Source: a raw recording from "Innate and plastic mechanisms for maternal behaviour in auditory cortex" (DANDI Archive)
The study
Virgin female mice can learn to retrieve isolated pups while co-housed with a mother and litter. The authors imaged calcium in excitatory or inhibitory auditory cortex neurons while playing tones, pup calls and altered calls, to ask how much cortical sensitivity to pup calls is innate and how experience and oxytocin shape it.

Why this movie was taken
NV50 (C57BL/6) was tested for retrieval every 12 h and imaged 24 h before, at, and 24 h after first retrieval; this is the first-retrieval stage. Pup calls morphed in tempo (changed inter-syllable interval) were played. The session label includes 71b, listed as a prototype call, and numbers that probably denote morph versions (unsure). Sound times are not stored, so responses cannot be tied to a particular sound. In vivo two-photon imaging of excitatory neurons; the indicator is not named; a cell brightens as calcium rises with firing. One grey panel: 232 frames at about 3.9 per second, 0 to 59.14 s, from raw frames 1617-1850 of 2020. Three-frame (0.8 s) running mean, slight spatial smoothing, fixed contrast, no motion or bleaching correction. Brief events are blurred, and whole-field shifts may be movement. Scale not recorded; the view may be rotated or mirrored.

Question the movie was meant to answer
Which excitatory cells, if any, change brightness while tempo-morphed pup calls are played at this stage, and when?

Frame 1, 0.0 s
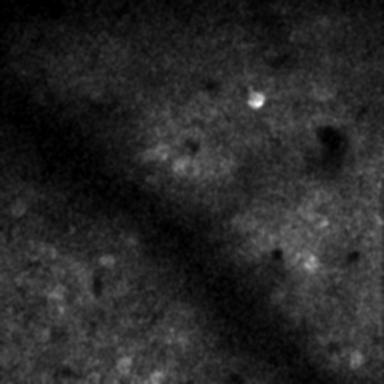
Excitatory neurons of auditory cortex, probably in the upper layers, are being watched through their calcium. When such a neuron spikes, voltage-gated channels admit calcium, the indicator brightens within a fraction of a second, and the signal decays more slowly as calcium is pumped out. Thalamic and local excitatory inputs drive these cells, while inhibitory neurons normally keep firing sparse and selective. Pup calls are trains of syllables, so changing the gap between syllables asks how tightly each cell's response depends on call rhythm, here in a female that has just begun retrieving pups.

At this moment the population looks largely quiet: most somata barely stand out from the neuropil, the diffuse glow of labelled dendrites and axons, and only a few scattered cell bodies are modestly brighter. One compact round cell with a short process far outshines the rest. It may be firing strongly, or it may be overloaded with indicator or unhealthy, with high resting calcium; only its change over time can help separate these. A broad, soft-edged dark band crossing the tissue is probably the shadow of a surface blood vessel, and the smaller dark gaps are probably vessels in cross-section, so darkness there does not mean silent neurons.

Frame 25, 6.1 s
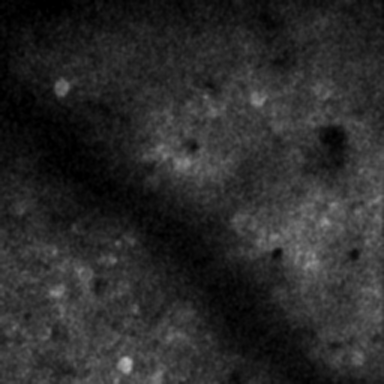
Individual excitatory neurons are firing in separate bouts while most of their neighbours stay near baseline, the sparse activity expected when inhibition restrains the population. The brightest cell from the start dims within about a second, brightens again to a second peak near 4 s, then fades. This repeated rise and fall shows live calcium dynamics and argues against the overloaded or unhealthy cell considered earlier.

Across the vessel shadow, a previously faint neuron climbs steeply from 1 to 2 s, probably during a spike burst, and declines from about 3 s. At its peak two thin processes light up, probably dendrites carrying calcium from back-propagating spikes. They fade by 3 s while the soma stays bright. Somata also decay more slowly than dendrites in other cortex in vivo (PMC6974354), but this soma is partly clipped at the display ceiling until almost 5 s, which exaggerates the difference.

Between 4.1 and 4.6 s, a triangular soma with a thin process appears beside the large dark vessel profile and is gone again, a short bout or a slight focus shift. Another soma, at the far edge of the shadow, emerges from 5 s. Because these cells peak at different times and the tissue does not slide sideways, movement is an unlikely cause of the larger changes. Whether calls or ongoing cortical activity drove them cannot be told.

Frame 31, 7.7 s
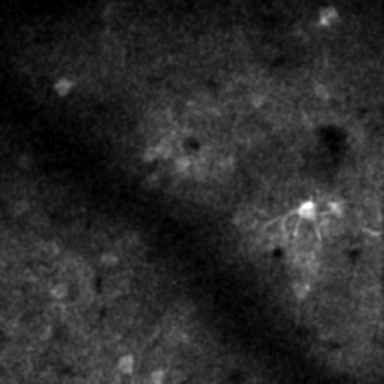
Two neighbouring excitatory neurons fire one after the other, the second much more strongly. The first brightens from about 6 s and levels off near 7.2 s. Beside it, a cell that had blended into the neuropil climbs steeply from 7.2 s to become the brightest in the field, probably during a burst. Several branches fanning from its soma light up too, probably basal dendrites carrying calcium from back-propagating spikes; temporal averaging hides whether soma or dendrites led. Their different timing could reflect shared input at different strengths, or unrelated firing.

The soma at the shadow's far edge peaks near 6.7 s and is already falling, and a distant soma near the tissue's margin emerges by 7.4 s, so activity is not confined to one cluster.

The neuropil itself glows about 6 to 8% more strongly from 5.9 s onward, on both sides of the shadow. This could report widespread activity in dendrites and axons just before and during these bouts. A slight focus shift could add to it, although the staggered rise and fall of the individual somata still favours firing.

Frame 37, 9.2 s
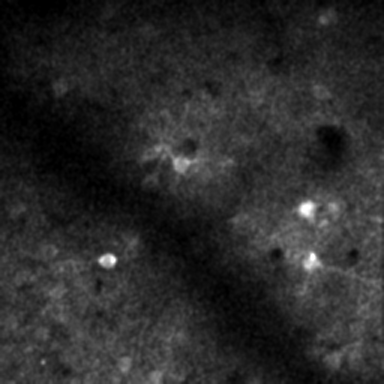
Three well-separated excitatory neurons become active almost together, a more synchronized event than the staggered bouts before. From 9.0 s, one cell across the vessel shadow and another near the previous burster climb steeply and are still rising at 9.2 s. The second lights a long thin process and a shorter one, probably dendrites carrying calcium from back-propagating spikes. A third soma, beside a small vessel, strengthens at 9.2 s with its branches. Such clustered onsets could reflect shared input, perhaps sound-driven, or a spontaneous network event; most neighbours do not join, so recruitment remains selective. Their onsets fall within the averaging window, so their order cannot be judged.

The neuropil, which had settled by about 8.7 s across the shadow, brightens there again by about 8% at 9.2 s. Widespread synaptic or axonal activity would produce this along with the somatic onsets, although a small focus shift cannot be excluded.

The earlier burster keeps a bright soma while its dendrites fade from about 8.2 to 9.0 s, which fits faster clearance in thin branches, though the soma is partly clipped until 9.5 s. The distant soma that emerged by 7.4 s dims towards baseline.

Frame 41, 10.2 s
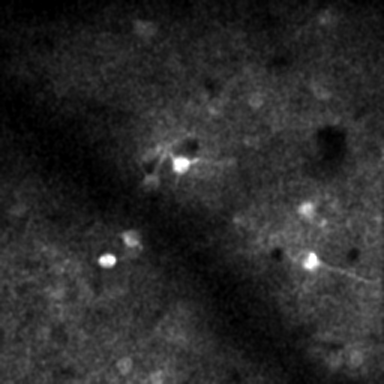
The synchronized event outlasts its onset and recruits further excitatory neurons. The neuron beside the small vessel climbs to the display ceiling at 9.5 to 10.0 s, only about 0.2 s behind the other two, a lag too short to resolve here. Its stout proximal dendrites brighten with the soma, so a spike burst explains its rise well. By 10.2 s those branches are weakening while the soma stays bright.

The other two stay bright. One keeps its long process lit while its shorter branch fades; the other's thin process, visible near 9.5 s, is lost by 10.2 s. Next to the latter, a neighbour rises from 9.5 s, about half a second after the group, probably firing later or less intensely, and a soma at the distant margin emerges too. The earlier burster continues to decay, probably clearing calcium. The diffuse neuropil glow fades after 10.0 s while the active somata stay bright.

A faint rounded profile with a process appears near the vessel-side neuron, framed by that neuron's brightened branches; it could be a weakly active neighbour or part of the same arbor. The later recruits could reflect spreading local excitation or separate inputs; no sound times can decide.

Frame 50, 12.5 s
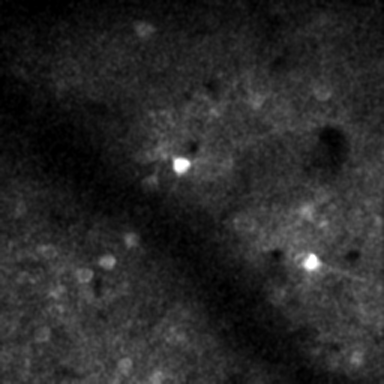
The synchronized event breaks up: some excitatory neurons fall silent while two fire again together. Across the vessel shadow, the cell from the group dims steeply from 10.2 to about 11.3 s, then levels off at a modest glow, and its neighbour fades alongside it. This fits calcium being pumped out after spiking stops or slows. The earlier burster also fades.

The vessel-side neuron dims slightly by 11.0 s, then rebounds by 11.5 to 11.8 s as its short processes reappear, probably a renewed spike burst. The neuron with the long process dips and recovers at nearly the same time, its process rebrightening to 11.8 s, so these two distant cells probably received drive together a second time. The long process weakens by 12.5 s while both somata stay near the display ceiling, so any early somatic decay is hidden.

The soma at the distant margin keeps brightening to 11.8 s before it falls, and a soma below the long-process neuron brightens briefly near 11.3 s together with a short process. A ring-like soma, probably with indicator excluded from its nucleus, is distinct at 12.5 s. Focus drift could explain it as well as weak firing.

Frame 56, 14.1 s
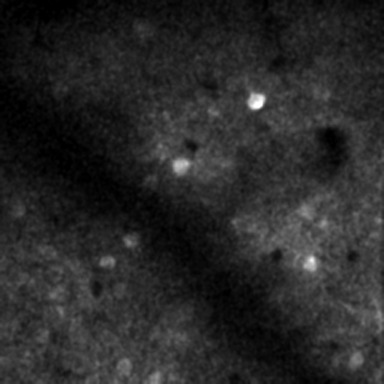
Activity returns to the neuron that was brightest at the very start as the last participants in the synchronized event wind down. Its soma barely stood out from the neuropil at 12.5 s, is clear by 13.1 s and keeps brightening to become the brightest in the field at 14.1 s. Its climb outlasts the 0.8 s averaging window, suggesting continued spiking rather than one brief burst. A third strong rise after those near 0 and 4 s confirms a healthy cell that fires and recovers. No dendrites light up with it; they may lie outside the focal plane.

Meanwhile the vessel-side neuron and the neuron with the long process dim steadily and almost in parallel, probably as spiking stops or slows and calcium is pumped out. The long process is lost by about 13.6 s while its soma still glows. The opposite trends make a whole-field shift an unlikely cause.

Across the vessel shadow, one ring-like soma blends back into the neuropil beside a dark gap that changes shape, so focus may contribute there. This serial firing could reflect different call preferences or ongoing cortical activity.

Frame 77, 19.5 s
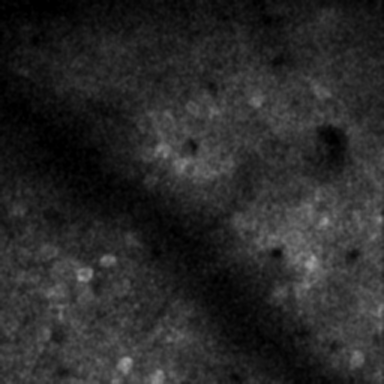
Firing passes back to the neuron across the vessel shadow that burst at 1 to 2 s, as the previous burster falls quiet. That previous burster drops steeply from 14.1 to about 15.9 s, fitting calcium being pumped out after spiking stops, then makes a small, brief rise near 17.7 s, perhaps from a few more spikes.

The returning neuron is only modestly bright at 15.9 s but dominates the field by 16.9 s, probably after a spike burst, then declines over the next two to three seconds. Its fast rise and slower decay, opposite to the first cell's fall, favour firing over a whole-field shift.

Of the two lingering participants in the synchronized event, the vessel-side neuron fades into the neuropil by about 18 s. The long-process neuron brightens again at 15.9 s, so its decline is not a single uninterrupted clearance. A short process below it shows at 17.7 s together with a small soma nearer the shadow; because those two brighten and fade together, the process more likely belongs to that soma.

By 19.5 s the population is nearly quiet. A ring-like soma stands out, and weak firing and focus drift both remain possible.

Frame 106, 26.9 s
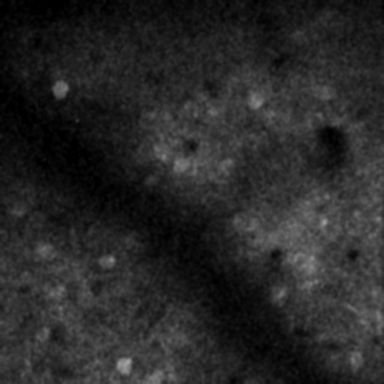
Several excitatory neurons fire within about two seconds, then the population quiets until another cell becomes active. The ring-like soma across the shadow brightens from 19.5 s, is clearest near 20.0 s and fades after 21 s; the small soma and short process below the long-process neuron light up again at 20.2 s. Two somata on the ring's side follow, bright by 20.7 s. One is the cell that joined the synchronized event near 9 s; the stronger is the neuron that burst near 2 and 17 s, and it lights a long thin process along the same path as at 2 s, probably a dendrite carrying calcium from back-propagating spikes. That process is lost by 22.0 s while its soma stays bright, though the soma is clipped until then. Both fade to a modest glow by about 24.3 s, with a small second rise in the stronger one near 23.6 s.

The ring reappears faintly at 25.6 s, so its visibility may depend partly on focus, and a nearby soma brightens modestly then.

By 26.9 s, the soma at the shadow's far edge, last active near 7 s, stands out again on the opposite side from the pair. Its isolated appearance favours firing, but its subsequent decay is needed to confirm this.

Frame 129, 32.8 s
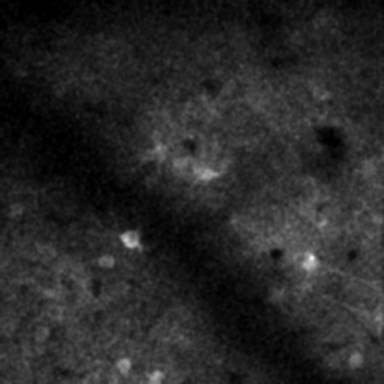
Excitatory neurons fire in two separate episodes with a quiet gap between them. Near the tissue's margin, the repeat burster peaks near 27.6 s with its process faintly lit, and its immediate neighbour reaches the display ceiling about a second later, lighting a thin process above it. Both then decay, the first to a modest glow by 30.7 s and the neighbour by about 31.7 s. Their sequence could reflect local excitation or separately timed inputs. Across the vessel shadow, the small soma and its short process, probably a dendrite, also brighten at 27.9 s and fade by 29.7 s. The shadow-edge soma from 26.9 s peaks near 27.6 s and has nearly disappeared by 29.7 s, strengthening the case that it fired.

The ring-like soma shows briefly near 30.7 s. Activity resumes from 31.2 s, when a tapered structure flares beside a small vessel, peaks at 32.0 s and then dims. It is probably a dendrite or a soma only grazed by the focal plane. By 32.8 s, two members of the group at 10 s are bright again on opposite sides of the shadow: the long-process neuron, with that process lit, and the neighbour of the cell across the shadow. Their renewed pairing could reflect shared input or chance.

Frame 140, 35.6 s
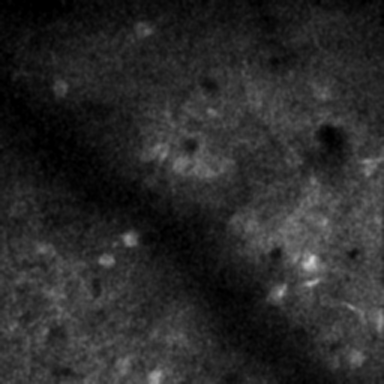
One neuron keeps firing while brief bouts around it end, and then several structures appear at once. The neuron with the long process dims slightly by 33.8 s, then rebrightens at 34.3 to 34.6 s with that process lit again, so it probably fired a second burst. Across the vessel shadow, the other neuron bright at 32.8 s only declines after 33 s, as expected when calcium is pumped out after firing. Beside the fading tapered structure, the vessel-side neuron of the 10 s group peaks near 33.8 s and drops by 34.3 s, a short, much weaker bout than before.

The distant-margin soma that was active from 10 to 12 s emerges again by 34.6 s. At 35.6 s the shadow-edge soma, the small soma below the persistent neuron with its short bright process, and branches near the tissue margin appear nearly together. The small soma and its process have brightened together several times before, so they probably fired again. Still, the long process vanishes and a ring-like soma gives way to a dark gap, so a focus shift may contribute; later decay at different rates would favour firing.

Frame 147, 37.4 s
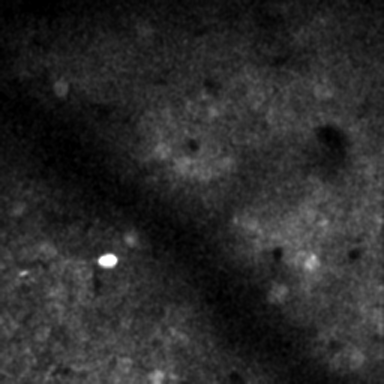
One excitatory neuron across the vessel shadow fires intensely while the group that appeared at 35.6 s winds down. It is the cell that joined the synchronized event near 9 s and fired again near 21 s. It glows modestly until 36.1 s, strengthens at 36.4 s, and by 36.9 s outshines everything else, probably after a strong spike burst. It stays clipped at the top of the display through 37.4 s, so its true peak and any early decay are hidden. Its immediate neighbour only dims, which argues against a focus shift. By 36.9 s a short, distant process also lights up; it could be a dendrite of this cell, faintly linked to it, or belong to another neuron, and it stayed dark during this cell's bout near 10 s. The surrounding neuropil also brightens by about 5 to 6% from 36.9 s, as it did around the synchronized event, which could report broader input.

In the earlier group, the short process and margin branches fade by about 36.9 s, while several somata dim but remain visible. One distant soma instead peaks near 36.1 to 36.4 s before fading. These unequal time courses support firing in at least some members, although focus may contribute.

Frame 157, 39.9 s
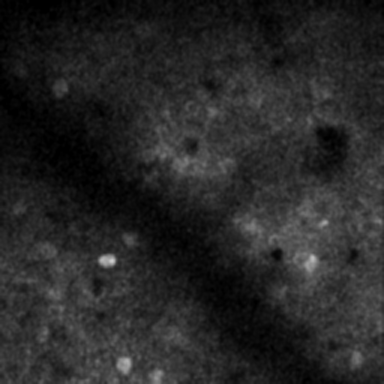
The repeat burster, on the same side of the vessel shadow, fires a strong bout as the previous burster recovers. It is indistinct at 37.9 s, clear by 38.1 s and brightest at 38.7 s, when its long thin process lights up along the path seen at 2 and 21 s, pointing toward the shadow. This is probably a dendrite carrying calcium from back-propagating spikes. The process loses half its signal within about 0.4 s, while the soma, barely clipped this time, takes about 0.8 s and still glows at 39.9 s, a cleaner case for faster clearance in thin branches.

The earlier burster loses its clipped brightness after about 38.1 s, holds a lower plateau until about 39.4 s, then fades, remaining the brightest soma at 39.9 s. The plateau suggests further spikes rather than clearance alone. The short distant process rises and falls with it, brightening again weakly near 38.4 s, so the two may belong together, though its parent cell is unsettled.

Across the shadow, the soma at its far edge brightens at 38.1 to 38.4 s, almost with the repeat burster, then dims by 39.9 s. Shared input, separate call-related inputs and ongoing activity all remain possible.

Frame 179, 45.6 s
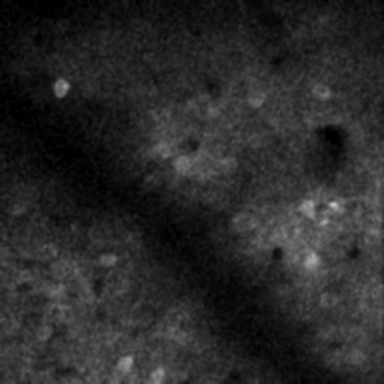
One excitatory neuron fires an intense bout. Between 39.9 and 41.0 s, the long-process neuron, lying between two small vessels, rises from a modest glow to the display ceiling, and its long process running to the tissue margin and a shorter branch light up with it, as they did near 10 s. These are probably dendrites invaded by back-propagating spikes. The short branch is lost and the long one faint by 41.7 s, both gone by 42.8 s, while the soma declines until 45.6 s. This fits faster clearance in thin branches, though clipping until about 42.8 s hides the soma's early decay.

Other cells fire on their own schedules. The initially brightest cell flickers at 41.7 s. Across the shadow, the most recent burster dims, then flares again at about 42.5 s, probably a second bout. The soma at the shadow's far edge rises from about 42.5 s, peaks at 44.0 s and still glows at 45.6 s, suggesting repeated spiking or slow clearance.

At 45.6 s, the two neighbouring neurons that fired in turn at 6 to 8 s emerge together above the decaying neuron. Their joint return favours shared drive, although ring-like somata also sharpen elsewhere, so focus may contribute.

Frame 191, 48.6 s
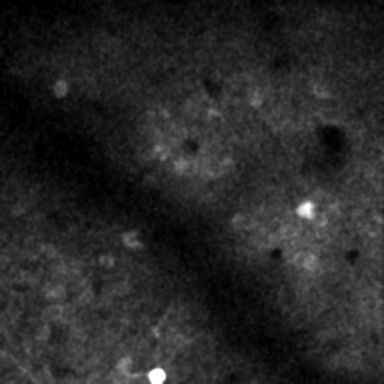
Two excitatory neurons on opposite sides of the vessel shadow fire strong, overlapping bouts with different time courses. The larger of the neighbouring pair from 6 to 8 s climbs quickly to a peak near 46.6 to 47.1 s and stays bright through 48.6 s, while its smaller partner peaks near 46.9 s and fades by about 48.1 s. That decay favours firing over the focus shift considered earlier. Thin processes below the pair light at 46.1 s and are lost by about 47.4 s; they lie where branches fanned from the larger neuron at 7.7 s, so they are probably its dendrites.

Across the shadow, a modestly glowing soma at the tissue margin strengthens from about 47.1 s and reaches the display ceiling by 48.1 s, suggesting sustained spiking. It is the immediate neighbour of the repeat burster and last reached the ceiling near 29 s. A short process beside it and thin lines above it and towards the margin appear by 48.4 to 48.6 s; some are probably its dendrites, invaded by back-propagating spikes.

The soma at the shadow's far edge dims, then recovers slightly near 48.4 s, perhaps from a few spikes. The neighbour cell last active near 33 s re-emerges beside the shadow only at 48.6 s, so firing and focus remain possible.

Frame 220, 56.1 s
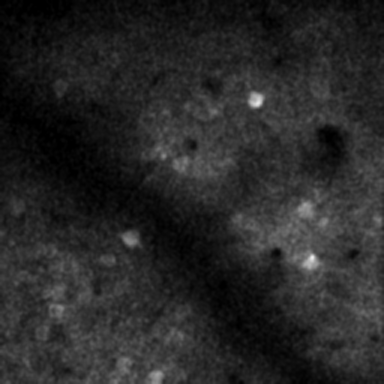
Two neighbouring excitatory neurons fire strong bouts in sequence, and others join the second. The neuron between the two small vessels, faint at 48.6 s, reaches the display ceiling by 49.9 s, lighting the same long process and shorter branch as at 41 s. This repetition strengthens their identification as its dendrites. Above it, the neuron active at 48.6 s first dims, then flares at 51.2 s with branches fanning from its soma, probably a second, stronger burst. Its branches are almost lost by 52.2 s while the soma stays clipped to about 53.5 s, then declines. The shadow-edge soma peaks near 51.5 s and the vessel-side neuron near 51.7 s, more weakly, so the burst may have shared input with distant cells.

Across the shadow, the clipped soma dims clearly by 53.5 s. A small spot above it, beside the line that lit with its onset, flashes from 53.0 to 53.8 s as the soma falls; this could be a local dendritic signal or another cell's bouton.

The initially brightest cell peaks at 53 s, dips, and peaks again at 55.6 s, when a ring-like soma also brightens. By 56.1 s the neuron between the vessels and the soma beside the shadow brighten modestly, perhaps from renewed spiking.

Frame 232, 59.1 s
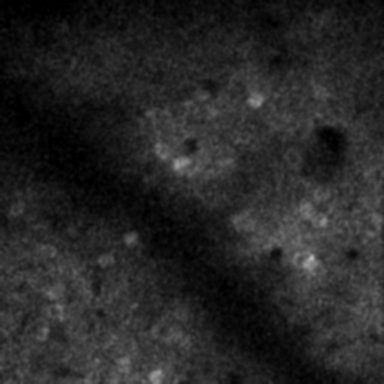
One excitatory neuron fires a short, strong bout while the other recently active cells wind down. This soma beside a small vessel, probably the vessel-side neuron of earlier notes, barely exceeds the neuropil at 56.1 s, climbs steeply by 56.6 s and peaks near 57.1 s. Two short processes light up with it, probably proximal dendrites carrying calcium from back-propagating spikes. They are lost by 57.6 s while the soma fades to a modest glow by 58.6 s, again fitting faster clearance in thin branches.

Meanwhile the distant soma dims until about 57.6 s and then levels off, and the shadow-edge soma and earlier bursters also decline, as expected if their spiking stopped. These opposite trends favour firing over movement. The ring-like soma fades after 57.1 s and another ring appears beside the neuron between vessels, so slight focus drift remains possible.

The recording ends with the population nearly quiet: a few cells fired repeated, staggered bouts, but without sound times their tempo preference remains unknown.

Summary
Excitatory auditory cortex neurons report spiking through calcium: it enters quickly with spikes and is pumped out more slowly. Most cells stayed near baseline while a small subset fired separate bouts, as expected where inhibition keeps activity sparse. The initially brightest cell dimmed, brightened again near 4 and 14 s, and fired twice more at 53 to 56 s. Around 9 s, a neuron beside a small vessel, a neuron between two small vessels and a neuron across the vessel shadow became active within about 0.2 s, too close to order; two of them rebounded together near 11.5 s, and by 12.5 s the group had broken up. The neuropil glow rose by about 6 to 8% from 6 to 8 s and again at 9 to 10 s. Firing then passed among individual cells and small groups. Across the shadow, three different neurons fired strongly: one at 9, 21 and 37 s, one at 2, 17, 21, 28, 39 and 42.5 s, and its neighbour at 29 and 48 s. The neuron between vessels flared at 41 and 49.9 s. After a last bout near 57 s by the vessel-side cell, the population was nearly quiet at 59.1 s. Slight focus shifts complicate the weaker events.

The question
The movie answers this partly. It shows which cells changed and when: the vessel-side neuron (9 to 13, 34, 52 and 57 s), the neuron between vessels (9 to 14, 33 to 35, 41 and 49.9 s), the three neurons across the shadow named above, the initially brightest cell, a neighbouring pair (7 to 8 and 47 s, one again at 51 s), and several others with shorter bouts. The 10.2 s frame shows the clearest group; 0.0, 26.9 and 59.1 s show its three cells much dimmer. Weaker changes, such as those at 35.6 s, may include focus shifts. Without sound times, the movie cannot show that calls or their tempo drove any bout, or how first retrieval affected them. A recording of what appears to be the same field with pure tones, 24 h before first retrieval, shows similarly staggered bouts, so this pattern alone is not a signature of calls or of retrieval.

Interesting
1. The same neurons fire repeatedly but in changing company: the neuron between vessels joins a group at 10 s but dominates at 41 s, and a neighbouring pair fires together near 8 and 47 s while only one bursts at 51 s. This could mean flexible ensembles or partly overlapping call preferences. I am fairly sure of the repetition, unsure of the cause. Sound-aligned repeats and silent trials would test it.

2. Thin processes light up with strong bouts, then fade before their somata. In the bout at 38.7 s, where the soma barely clips, the process halves in about 0.4 s and the soma in about 0.8 s. Faster dendritic than somatic decay is also reported in visual cortex (PMC6974354). Most other strong bouts clip the soma, which exaggerates the difference, and weak dendritic signal or focus could contribute. I am moderately sure; fast, unclipped imaging of soma and dendrite with recorded spikes would test it.

3. The neuropil brightens across the field from about 6 s, before the pair bursts, and again with the group at 9 to 10 s and the intense bout at 37 s. It could be widespread input to dendrites and axons, perhaps sound-driven, or a small focus or light change. Different tissue regions peak at different moments, which favours activity, but my confidence is low to moderate; sound times and motion-corrected volumetric imaging would separate these.

